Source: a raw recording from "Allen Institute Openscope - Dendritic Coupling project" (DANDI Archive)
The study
Awake head-fixed mice, free to run on a wheel, are habituated to Gabor-patch sequences and natural movies whose patterns are violated in later sessions. The collection was made to ask whether coupling between apical dendrites and cell bodies of pyramidal neurons depends on how well visual input matches predictions.

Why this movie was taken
It covers a blank screen (0 to 9.8 s), then regular Gabor sequences without violations (9.8 to 50.1 s; four 0.3 s images then 0.3 s blank, repeating every 1.5 s). Male mouse 644972 (Rbp4-Cre;Camk2a-tTA;Ai93, 156 days old), posteromedial visual area. GCaMP6f in layer 5 pyramidal neurons brightens as calcium rises. Two planes were recorded simultaneously by two-photon: left, nominal depth 19 µm, aimed at apical dendrites; right, 298 µm, aimed at cell bodies. Bright cells can ghost at the same spot in the other panel. Recorded running speed is about zero throughout. Movies were motion-corrected and denoised by the authors; three raw frames (9.5 Hz) are averaged per frame, about 0.31 s, so single Gabor images are poorly resolved. Contrast is fixed but separate for each panel, gamma 0.7. Scale not recorded; orientation may be rotated or mirrored.

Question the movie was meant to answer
How does calcium signal in each plane behave during blank screen and regular Gabor sequences, and do the two planes vary together?

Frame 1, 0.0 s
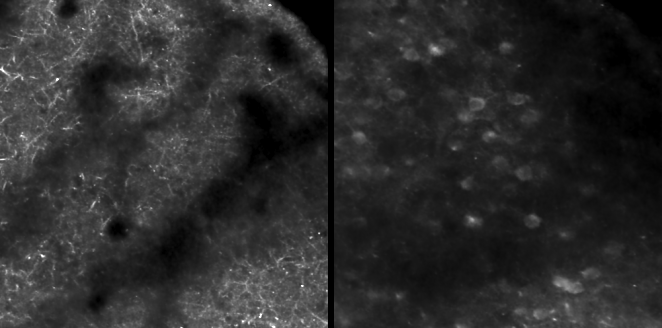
Layer 5 pyramidal neurons are the output cells of this posteromedial visual area, and each sends an apical dendrite up to branch into a tuft near the brain surface. From other work, feedback from higher areas and thalamus arrives largely on tufts, while basal dendrites near the soma receive more local and feedforward drive. Tuft calcium can come from synaptic input, local dendritic spikes or back-propagating action potentials; somatic calcium mostly follows firing. Recording both planes therefore tests how tightly the two compartments are coupled, here before and during a predictable Gabor sequence.

In the shallow plane, a dense felt of thin, beaded GCaMP6f-filled branches is broken by dark bands and spots, probably surface vessels that block light and exclude labelled processes. In the deeper plane, scattered cell bodies appear, several as rings because GCaMP6f stays largely out of the nucleus. Individual branches cannot be traced to particular somata.

The mouse is still and viewing a blank screen, so this is spontaneous activity. Most somata are dim and a few are brighter, including a compact cell in the close-up and a cluster beside it, but one frame cannot separate recent firing from strong expression or filled nuclei.

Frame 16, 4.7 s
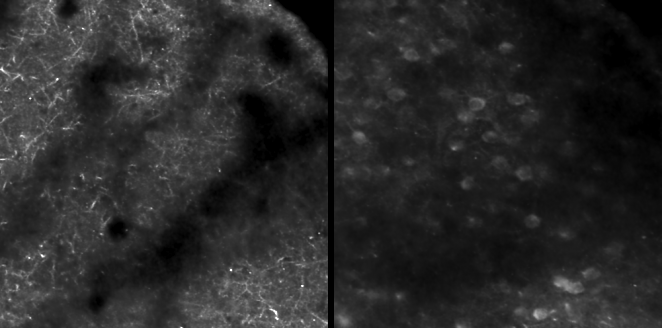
Individual layer 5 neurons fire sparsely without a stimulus, but one spontaneous event recruits both compartments. Two somata that were bright at the start dim by 0.6 s, just as the cell touching the large ring-shaped soma lights up and then fades by 1.6 s. At 2.8 s a cell far below the central soma flashes, and the central soma peaks one frame later, at 3.2 s; both are nearly back to baseline by 3.8 s. Such rapid decay suits brief spike bursts reported by GCaMP6f.

The tuft joins this event: at 2.5 to 3.2 s many short branches flare around the hooked vessel and beside the large one, while the diffuse glow between identifiable structures rises by about 10% in both planes. Shared input to the population would do this; out-of-focus light or leakage between planes may add to it.

Near the lower edge a soma lights up from 4.1 s and peaks at 4.4 s, when a curved tuft branch flares. The branch is still at its peak at 4.7 s, after the soma has lost about two thirds of its rise. They do not overlap, so ghosting is unlikely, but one coincidence cannot show that they belong to one neuron.

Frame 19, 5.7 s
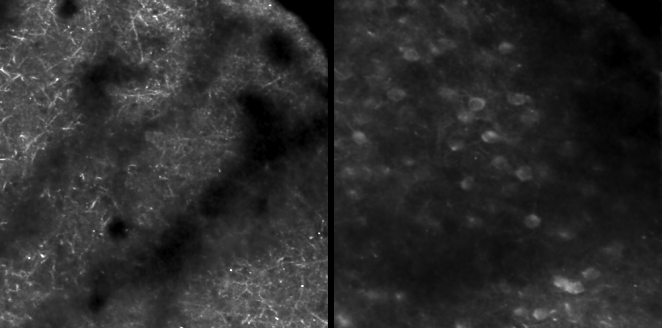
Activity keeps passing between individual layer 5 neurons, as expected for spontaneous firing before the Gabors. A soma at the corner of the deep plane, already glowing at 4.7 s, peaks near 5.0 s, loses about half its rise by 5.4 s and then decays more slowly. By 5.7 s a central soma has lit up, and a fainter spot appears away from it, while the large ring-shaped soma and most other neighbours hold steady. The central cell has probably just fired a short burst.

The curved tuft branch loses most of its signal between 4.7 and 5.0 s, one frame later than the sharp fall of the soma near the same edge, which only tails off from 5.0 to 5.7 s. The soma therefore rose first and fell first. That order allows a burst spreading into a tuft, but a branch that outlasts its soma does not suit simple faster clearance in thin dendrites, so the link stays open. No tuft branch clearly brightens with the central soma. Its tuft may not have been invaded, or may lie outside this thin shallow plane.

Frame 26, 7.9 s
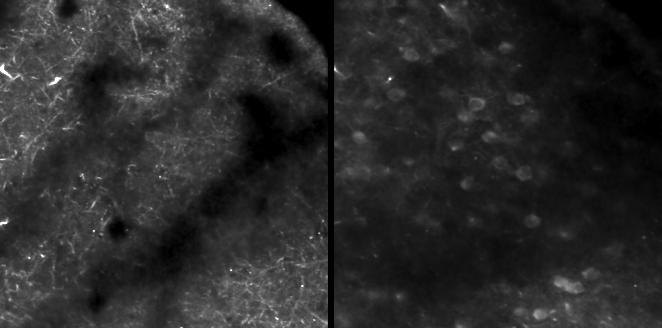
One layer 5 neuron fires repeatedly, and a second spontaneous event engages both compartments. The central soma brightens at 6.0 s, dips through 6.6 s, peaks higher at 6.9 s and nears baseline by 7.9 s. This probably reflects two bursts rather than one long calcium decay.

At 6.0 s a long, branched stretch of tuft flares near the upper edge, together with a blurred, probably out-of-focus soma in the deeper plane, and the diffuse glow of both planes rises by about 13%. The population as a whole is probably more active at that moment, not only these cells. The branch falls to about half by 6.3 s and is nearly gone by 6.6 s; the soma fades slightly more slowly. They could belong to one neuron, but the branch stays quiet during the central cell's stronger second burst, which argues against a consistent link with that cell.

By 7.9 s separate tuft segments flare at the side of the shallow plane, as expected from dendritic spikes or back-propagating bursts. Two bright spots in the deeper plane match their positions and are probably ghosts, not coupled activity.

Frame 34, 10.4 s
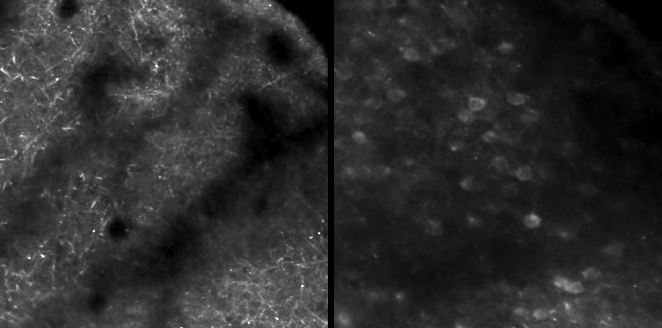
As the first Gabors start at 9.8 s, a diffuse calcium rise spreads through both planes, while few cells visibly fire. From about 9.8 to 10.4 s the glow between identifiable structures climbs by roughly 8% in the tuft plane and a little more in the cell-body plane, across almost the whole field. Visual drive could cause this, acting on many fine processes at once. Rises as large occurred during the blank at 2.8 and 6.0 s, however, so one onset cannot separate a response from another spontaneous upswing, and leakage between planes may contribute.

By 10.4 s one soma, between the central group and the bright cluster, clearly lights up after a faint rise at 10.1 s, a corner soma brightens weakly, and most neighbours add only a little. The first cell has probably fired a burst, but it also flashed during the blank.

Before onset, the flaring tuft segments stay bright through 8.2 s and largely fade by 8.8 s. The matching deep spots disappear with them, which supports ghosting. A diffuse deep glow peaks at 8.2 s without a matching tuft flare, so it is probably an out-of-focus soma or neuropil.

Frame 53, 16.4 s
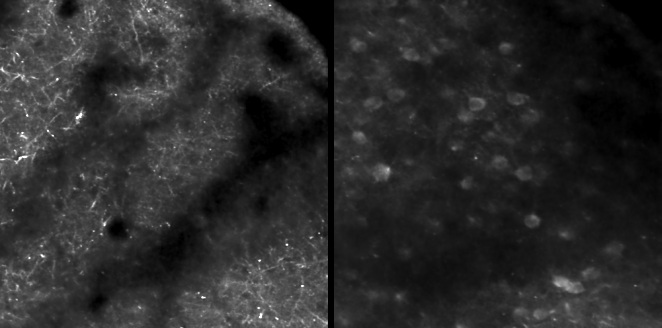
The tissue is more active than just before the Gabors, and its fluctuations are shared between planes without following the 1.5 s cycle. The diffuse glow stays raised and peaks in both planes near 12, 13.2 and 15.4 s. In awake mouse V1, neuropil signals are also coherent over wide areas [PMC5519560]; here they probably reflect joint activity of many processes, with some leakage between planes.

Single cells join at different moments. Three separated somata brighten in turn, peaking at 11.3 to 11.7 s, and largely fade by 12.3 s, while the central soma flickers beside them. The soma that lit at 10.4 s flares again at 13.2 and 15.4 s, about 0.4 and 1.1 s into a cycle, and is dim at 16.4 s, so its first flare now looks less like a reliable visual response. A cell in the bright cluster flares strongly at 12.9 s. A soma in the upper corner, silent during the blank, begins to burst.

At 13.2 s scattered tuft segments flare; most stay quiet during the soma's 15.4 s flare, arguing against a fixed link. At 16.4 s other segments light up with a different soma at a non-matching position, so ghosting is unlikely, but common input or chance could explain the pairing.

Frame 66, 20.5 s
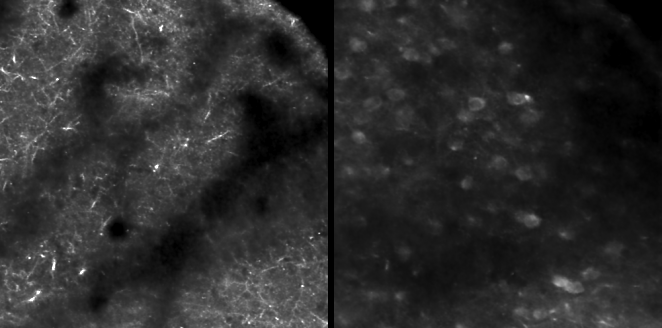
Layer 5 cell bodies and tufts become active at partly different moments, with one close pairing. The soma and tuft segments that were bright together at 16.4 s have both fallen sharply by 17.0 s, so their shared timing may reflect one neuron or common input. A cell in the bright cluster then flares strongly at 17.0 s and declines through 18.3 s, probably after a burst, without a widespread tuft flare.

From 18.3 s a second, lower cell of that group flares and peaks at 18.6 s, exactly when one lower tuft branch brightens and peaks. The branch has no deep match and lies away from the soma, so ghosting cannot explain it; it fades by 18.9 s while the soma takes longer. One neuron would fit, but this is a single coincidence.

Some branches near the upper corner and beside the hooked vessel brighten at 19.9 s. By 20.5 s short segments flare across much of the shallow plane, while the somata show only a small bright spot beside one cell and modest brightening around others. The segments could be parts of tufts whose somata lie outside the deep plane, or separate dendritic events. This flare falls about 0.2 s into a Gabor cycle, but the tuft was quiet at a similar phase at 17.6 s, arguing against reliable locking.

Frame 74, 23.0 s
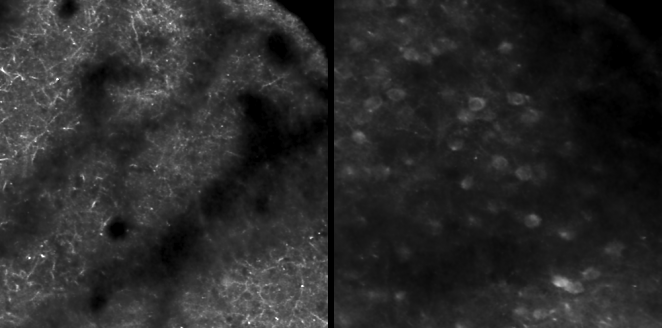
The widespread tuft activity is ending, then the tissue stays mostly quiet through almost a full Gabor cycle. The flaring segments remain bright at 20.8 s and have largely faded by 21.4 s, when a different set of branches lights up near the lower edge. Those have faded by 21.7 s, so two dendritic events, perhaps in different neurons, follow each other within about a second.

Several somata also brighten modestly at 20.8 s. The small spot beside one soma fades together with the first flare. It may be an apical trunk in cross-section, which would suit a deeper cell body feeding an active tuft, but continuity cannot be seen. During the second flare a dim soma brightens slightly at a non-matching position, whereas a short deep streak at 20.5 s overlaps a bright tuft segment and is probably a ghost.

Neither compartment repeats the episode after the next cycle starts at 21.8 s, further weakening the case for reliable Gabor locking.

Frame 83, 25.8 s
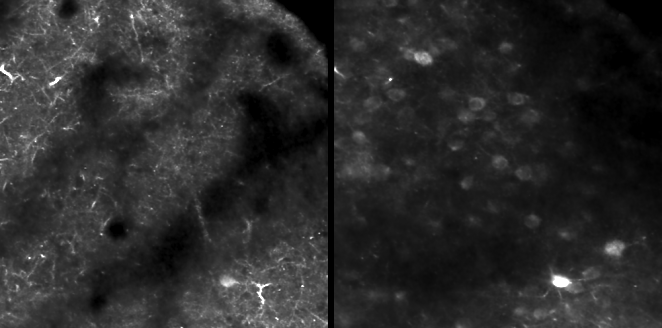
Several layer 5 neurons and separate stretches of tuft become strongly active at nearly the same time, the clearest pairing of identified structures so far. Until then, activity passes between single somata: one fades after 23.3 s, another flashes at 24.6 s during the blank, and two more brighten around 24.9 to 25.2 s.

By 25.8 s a cell in the bright cluster, the one that flared at 17.0 s, brightens so strongly that its basal dendrites appear, probably because a burst drives calcium into them as well as the soma. Two distant somata brighten with it.

A forked tuft branch lights up near the cluster's lateral position. The deep plane carries only a weaker, blurred trace of it, so the branch is probably real in the shallow plane, whereas the blob beside it overlies the flaring soma and is probably its ghost. Near the opposite edge, the same pair of tuft segments that flared at 7.9 s was already brightening at 25.2 s, before these somata, so that pair probably belongs to another neuron or dendritic event. Shared input could explain the timing. The event falls 1.0 s into a cycle, but one occurrence cannot establish Gabor locking.

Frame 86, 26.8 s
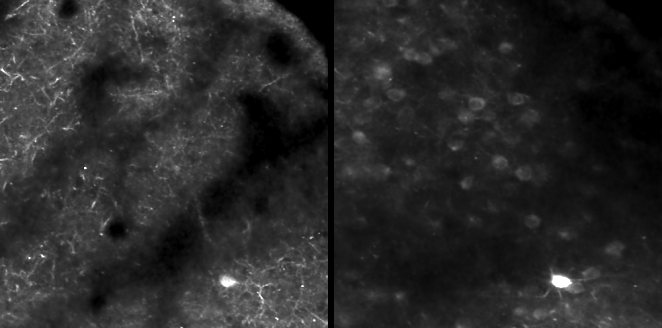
One cell in the bright cluster keeps its calcium high while the other neurons and branches active with it recover, so the shared episode breaks up into separate time courses. The cell's soma is too bright to read directly, but its ghost in the shallow plane peaks at 26.2 s and dips only slightly by 26.8 s, so somatic calcium has probably just passed a peak. Its basal dendrites and the forked tuft branch also peak at 26.2 s. The basal dendrites then lose about half their signal by 26.8 s and the fork most of it. A common peak with progressively faster recovery in thinner processes is what one neuron would show after a burst, although shared input could also align the peaks.

The two distant somata fall by 26.5 s. Tuft segments near the opposite edge fade over the same period, and two deep spots matching them vanish too, so those are probably ghosts.

The cluster cell stays bright through the blank and into the next cycle, so it is not following individual Gabors, as far as slow calcium clearance allows this to be judged. Another, blurred soma brightens at 26.8 s without a matching tuft flare.

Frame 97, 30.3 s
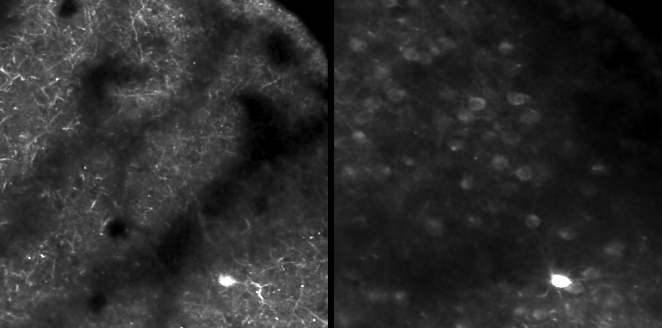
One cell in the bright cluster fires in repeated bursts, and its tuft candidate follows each one. The forked branch flares again at 27.1 to 27.4 s, with a short separate segment closer to the vessel, and has largely faded by 28.0 s. The saturated soma's ghost peaks with it, dims until about 29.3 s, and then rises together with the branch to a new peak at 30.3 s. The basal dendrites brighten at the same moments. This repeated pairing makes one neuron more likely, and the branch is far too bright to be leakage from its faint deep trace. Its faster decay then probably reflects quicker calcium clearance, though shared input remains possible.

The same cell's weaker flare at 17.0 s left the fork quiet, so perhaps only strong bursts engage the tuft. In V1 layer 5 neurons, many smaller somatic events likewise fade before reaching the tuft [PMC6974354].

The flares begin near 25.8, 27.1 and 29.9 s, from about 0.6 to 1.0 s into a cycle, and no comparable flare appears in the cycle between the last two. They give no firm evidence of locking.

Other somata act separately. A blurred one peaks at 27.4 s and decays slowly; another peaks at 28.4 s, with a faint process extending from it and no clear tuft flare.

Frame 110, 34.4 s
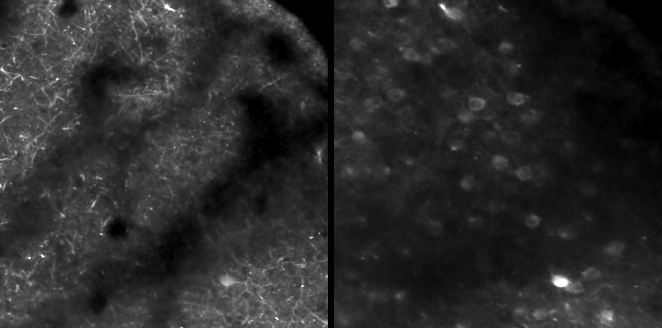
Both planes share another broad burst of activity, and the strongly bursting cell in the bright cluster takes part before it winds down. Its forked tuft candidate fades after 30.9 s, begins to rise at 32.1 s and flares strongly at 32.5 s, with the soma's ghost and basal dendrites brightening in the same frame. This is a further joint burst, only 0.2 s into a Gabor cycle, so the cell keeps no fixed phase.

Around it the population is active too. A group of short tuft segments flares beyond the hooked vessel at 32.1 to 32.8 s, a soma with a bright spot beside it peaks at 32.5 s, a second soma at 32.8 s and a third at 33.1 s, and the diffuse glow of both planes reaches one of its highest levels. Staggered peaks suit a shared upswing in input better than one synchronous volley.

Earlier, at 30.9 s, tuft segments near the upper edge flare with a blurred soma at a non-matching position; the soma fades more slowly, which allows one neuron or shared input. By 34.4 s the cluster soma is less saturated and its basal dendrites have faded, so firing has probably slowed. A deep cell near the upper edge then lights up with a tuft segment offset from it, so ghosting is unlikely.

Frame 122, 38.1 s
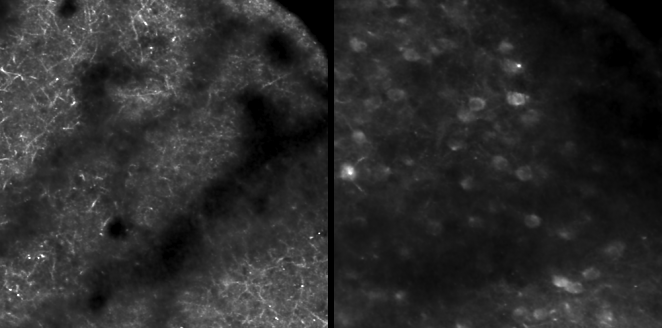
Layer 5 neurons take brief turns firing, and one episode again joins a soma to a scattered set of tuft branches. The upper-edge deep cell and tuft segment active at 34.4 s have mostly faded by 35.0 s. At 35.6 s a soma in the outer part of the deep plane lights up as several tuft segments flare, mostly between the hooked vessel and the same side. The segments hold through 35.9 s and largely fade by 36.2 s; the soma peaks at 35.9 s, is at about half by 36.2 s and nears baseline by 36.9 s. One neuron with faster dendritic clearance could do this. The same soma, however, fired with different tuft segments at 16.4 s and without a tuft flare at 24.6 s, so shared input or chance fits at least as well. A deep streak matching one segment is a ghost; the soma matches none.

Meanwhile the bursting cluster cell sinks toward its neighbours' level by 36.9 s. After a quiet second, three separate somatic sites brighten at 38.1 s: one shows thin, probably basal, dendrites, and another has a bright spot beside it, seen before, perhaps its apical trunk. The tuft brightens only locally. The two episodes fall 0.3 and 1.3 s into the cycle, so no common Gabor phase appears.

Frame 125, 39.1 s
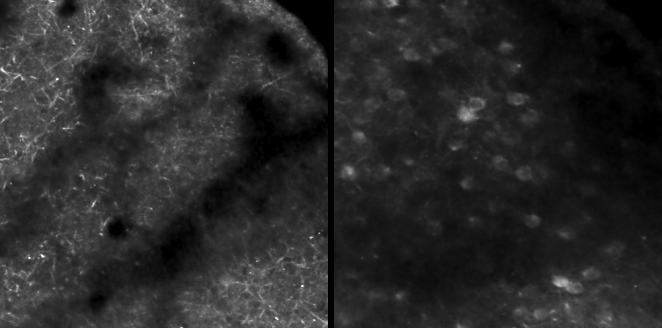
Activity passes to another layer 5 neuron as the three somatic sites active at 38.1 s recover. The soma pressed against the large ring-shaped cell starts to brighten at 38.4 s, rises clearly by 38.8 s and holds at 39.1 s, probably after a burst. The ring-shaped cell barely changes, so these close neighbours need not fire together. The rise spans about 0.1 to 0.8 s into a Gabor cycle, but the same cell also flashed during the blank screen, so a stimulus response remains unproven.

The edge cell peaks at 38.4 s, falls by about half by 38.8 s and is much dimmer by 39.1 s, with its thin dendrites fading alongside its soma. The spot beside its neighbour in that event dims with the nearby soma, which suits a neurite of that cell, though not necessarily its trunk. An upper-edge deep cell brightens by 38.8 s. A short tuft segment offset from it brightens one frame earlier, at 38.4 s, and holds at 38.8 s, so it is a possible partner, and another upper branch flares briefly at 38.4 s. No tuft branch clearly follows the soma beside the ring-shaped cell.

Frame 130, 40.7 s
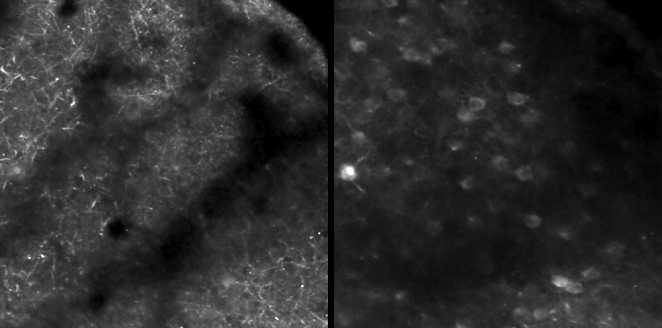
A layer 5 neuron at the edge of the deep plane begins a new, strong episode, while two others recover from theirs. The edge cell, apparently the one active at 38.1 s, settles through 40.0 s, brightens slightly at 40.3 s and flares by 40.7 s. Its rounded soma is now filled with signal and two thin processes stand out, so a burst has probably driven calcium into its proximal dendrites as well.

A small tuft segment beside the hooked vessel brightens with it at a non-matching position. The same segment also flared with this cell at 38.1 to 38.4 s, so it has now accompanied both episodes and is a good candidate for part of this neuron's tuft, although shared input could pair them too. A faint shallow glow over the soma itself is probably its ghost. A different branch near the upper edge flares at 40.3 s and fades as the soma peaks, so it does not share that time course.

The soma beside the large ring-shaped cell decays steadily after 39.4 s. Another, near the corner, rises from 39.7 s during the blank, peaks around 40.0 to 40.3 s and then dims. These staggered episodes still show no shared Gabor response.

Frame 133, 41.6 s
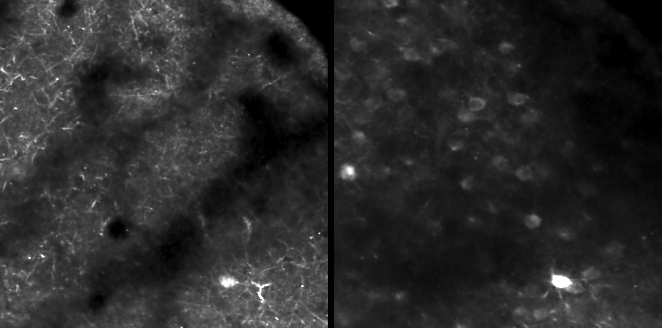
The bursting cell in the bright cluster fires strongly again, and its candidate tuft joins it. Between 41.0 and 41.3 s the soma saturates, basal dendrites emerge from it, and the same forked branch lights up in the shallow plane along with the separate segment closer to the vessel. The soma's ghost reappears, while the fork leaves only a faint deep trace, so it is not leakage from below. Another joint flare of this set, after about eight quiet seconds, strengthens the case for one neuron whose bursts engage its tuft. Both compartments rise within one frame interval, so back-propagation and a dendritic spike driving the burst cannot be told apart. The neighbouring soma pressed against it barely changes.

This burst starts around the blank at the end of a cycle, a different phase from the cell's earlier bursts, so nothing ties it to a particular Gabor image.

Elsewhere, an isolated soma flashes at 41.0 s and mostly recovers by 41.6 s without a clear tuft partner, while the edge cell passes its peak and dims as its processes fade.

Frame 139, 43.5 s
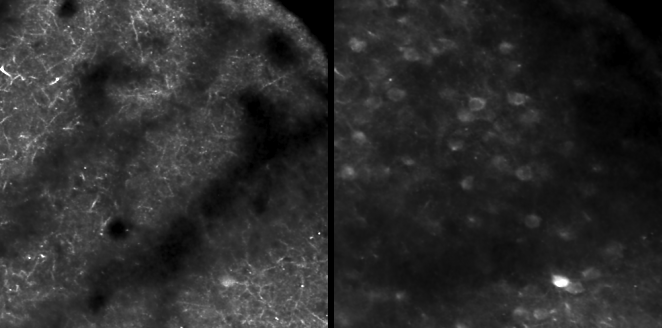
The bursting cluster cell recovers after its latest burst, with its candidate tuft recovering much faster than its soma. The forked branch and the separate segment closer to the vessel lose most of their excess signal by 41.9 s and are near baseline by 42.2 s. Basal dendrites also fade early, while the soma's ghost dims gradually and the soma is visibly less saturated by 43.5 s. Unlike after 25.8 s, no second burst follows within about a second. This suits one main burst followed by calcium clearance, probably quicker in thin dendrites, rather than continued firing. The next Gabor cycle, from 42.8 s, brings no rebound. The edge cell settles in parallel.

After about a second with only small local spots, two tuft segments flare at the outer edge at 43.5 s as a corner soma brightens. They are the same pair that flared at 7.9 and 25.5 s, so one neuron probably feeds both segments. The corner soma matches neither position and was silent at 7.9 s, so it is a doubtful source; shared input is possible. A fine deep spot and streak do match the segments and are probably ghosts.

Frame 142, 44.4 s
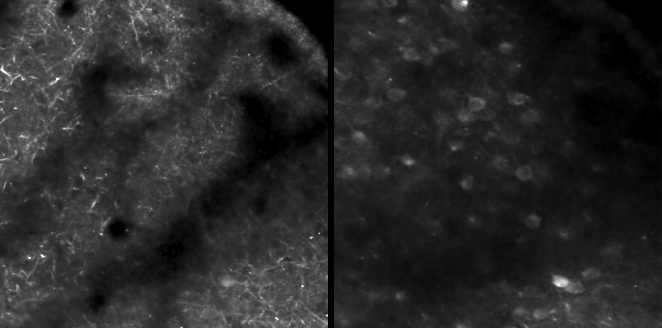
Activity passes from the tuft segments at the outer edge to two other layer 5 neurons, and the handover argues that those segments do not belong to the corner soma. The two segments grow stronger through 43.8 s while the corner soma is already dimming, and they largely fade by 44.4 s. This reverses the order seen in the bursting cluster cell, where the tuft cleared first. The corner soma has also burst many times since the Gabors began, mostly without these segments. I therefore favor another neuron, perhaps with its soma outside the deep plane, or a local dendritic event. The deep spot and streak rise and fall with the segments, supporting ghosting.

An upper-edge deep soma begins to brighten at 43.8 s and is strongly lit from 44.1 s, probably after a burst. A thin branch near that edge may brighten slightly with it, too weakly to establish a link. A second, smaller soma rises through 44.1 to 44.4 s with no clear tuft partner. Both rises start before the next Gabor onset at 44.3 s, so that onset cannot have triggered them. The cluster cell keeps dimming.

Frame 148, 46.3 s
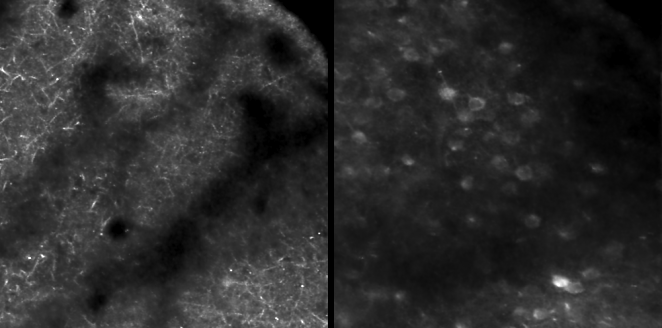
Layer 5 firing passes from the small soma that began rising before the last Gabor cycle to a neuron beside the large ring-shaped cell. The small soma keeps climbing to a peak around 45.1 s, holds most of it at 45.4 s, then nears baseline by 46.3 s. A rise lasting about a second suggests continued spiking rather than one brief burst. The upper-edge soma loses about half its signal by 44.8 s and most of it by 45.1 s. The cluster cell, which had been dimming, brightens modestly again from about 45.1 s without an obvious flare of its forked branch, as a smaller burst might do.

Tuft segments above the round vessel and nearer the outer edge brighten at 45.4 to 45.7 s and fade by 46.0 s. They start as the small soma's rise ends, so they do not share its time course; a tiny deep spot matching one is probably a ghost.

The second neuron lights up at 46.0 s and strengthens at 46.3 s, as a thin process with a bright spot at its end stands out, probably a calcium-filled neurite. A tuft segment near the upper edge flares at 46.0 s and dims as this soma rises, a possible but unproven partner. The soma's rise appears shortly after the 45.8 s Gabor onset, but its neighbours mostly hold steady.

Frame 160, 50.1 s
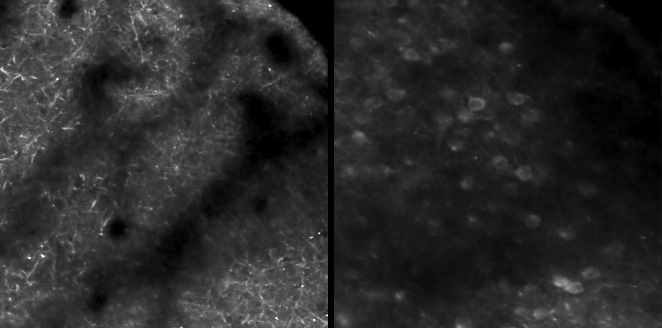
The neuron beside the large ring-shaped soma recovers from its burst, and activity returns to the tissue's edges. Its neurite and terminal spot largely fade by 47.0 s, ahead of the soma, which nears baseline by 48.2 s; calcium probably clears faster from the thin process. The cluster cell's small second rise peaks at 46.6 s and then subsides.

Tuft segments near the outer edge flare at 47.0 s, during the blank, as a corner soma starts a weak rise. At 47.9 s the soma jumps to its peak while edge segments flare again and the diffuse glow of both planes rises; the segments are mostly gone by 48.8 s and the soma has lost over half its signal. Two matched steps at non-matching positions suit one neuron or shared input, but this soma also fired near 5.0 s without these segments. At 49.5 s segments between the vessels flare without a clear somatic partner and are gone by 50.1 s.

To the end of the sequence, I see no calcium response repeating with the 1.5 s Gabor cycle in either plane. The planes do vary together in slow, irregular upswings of diffuse signal. Among identified structures, the cluster cell and its forked branch remain the most repeatable pair, though anatomical continuity is unproven.

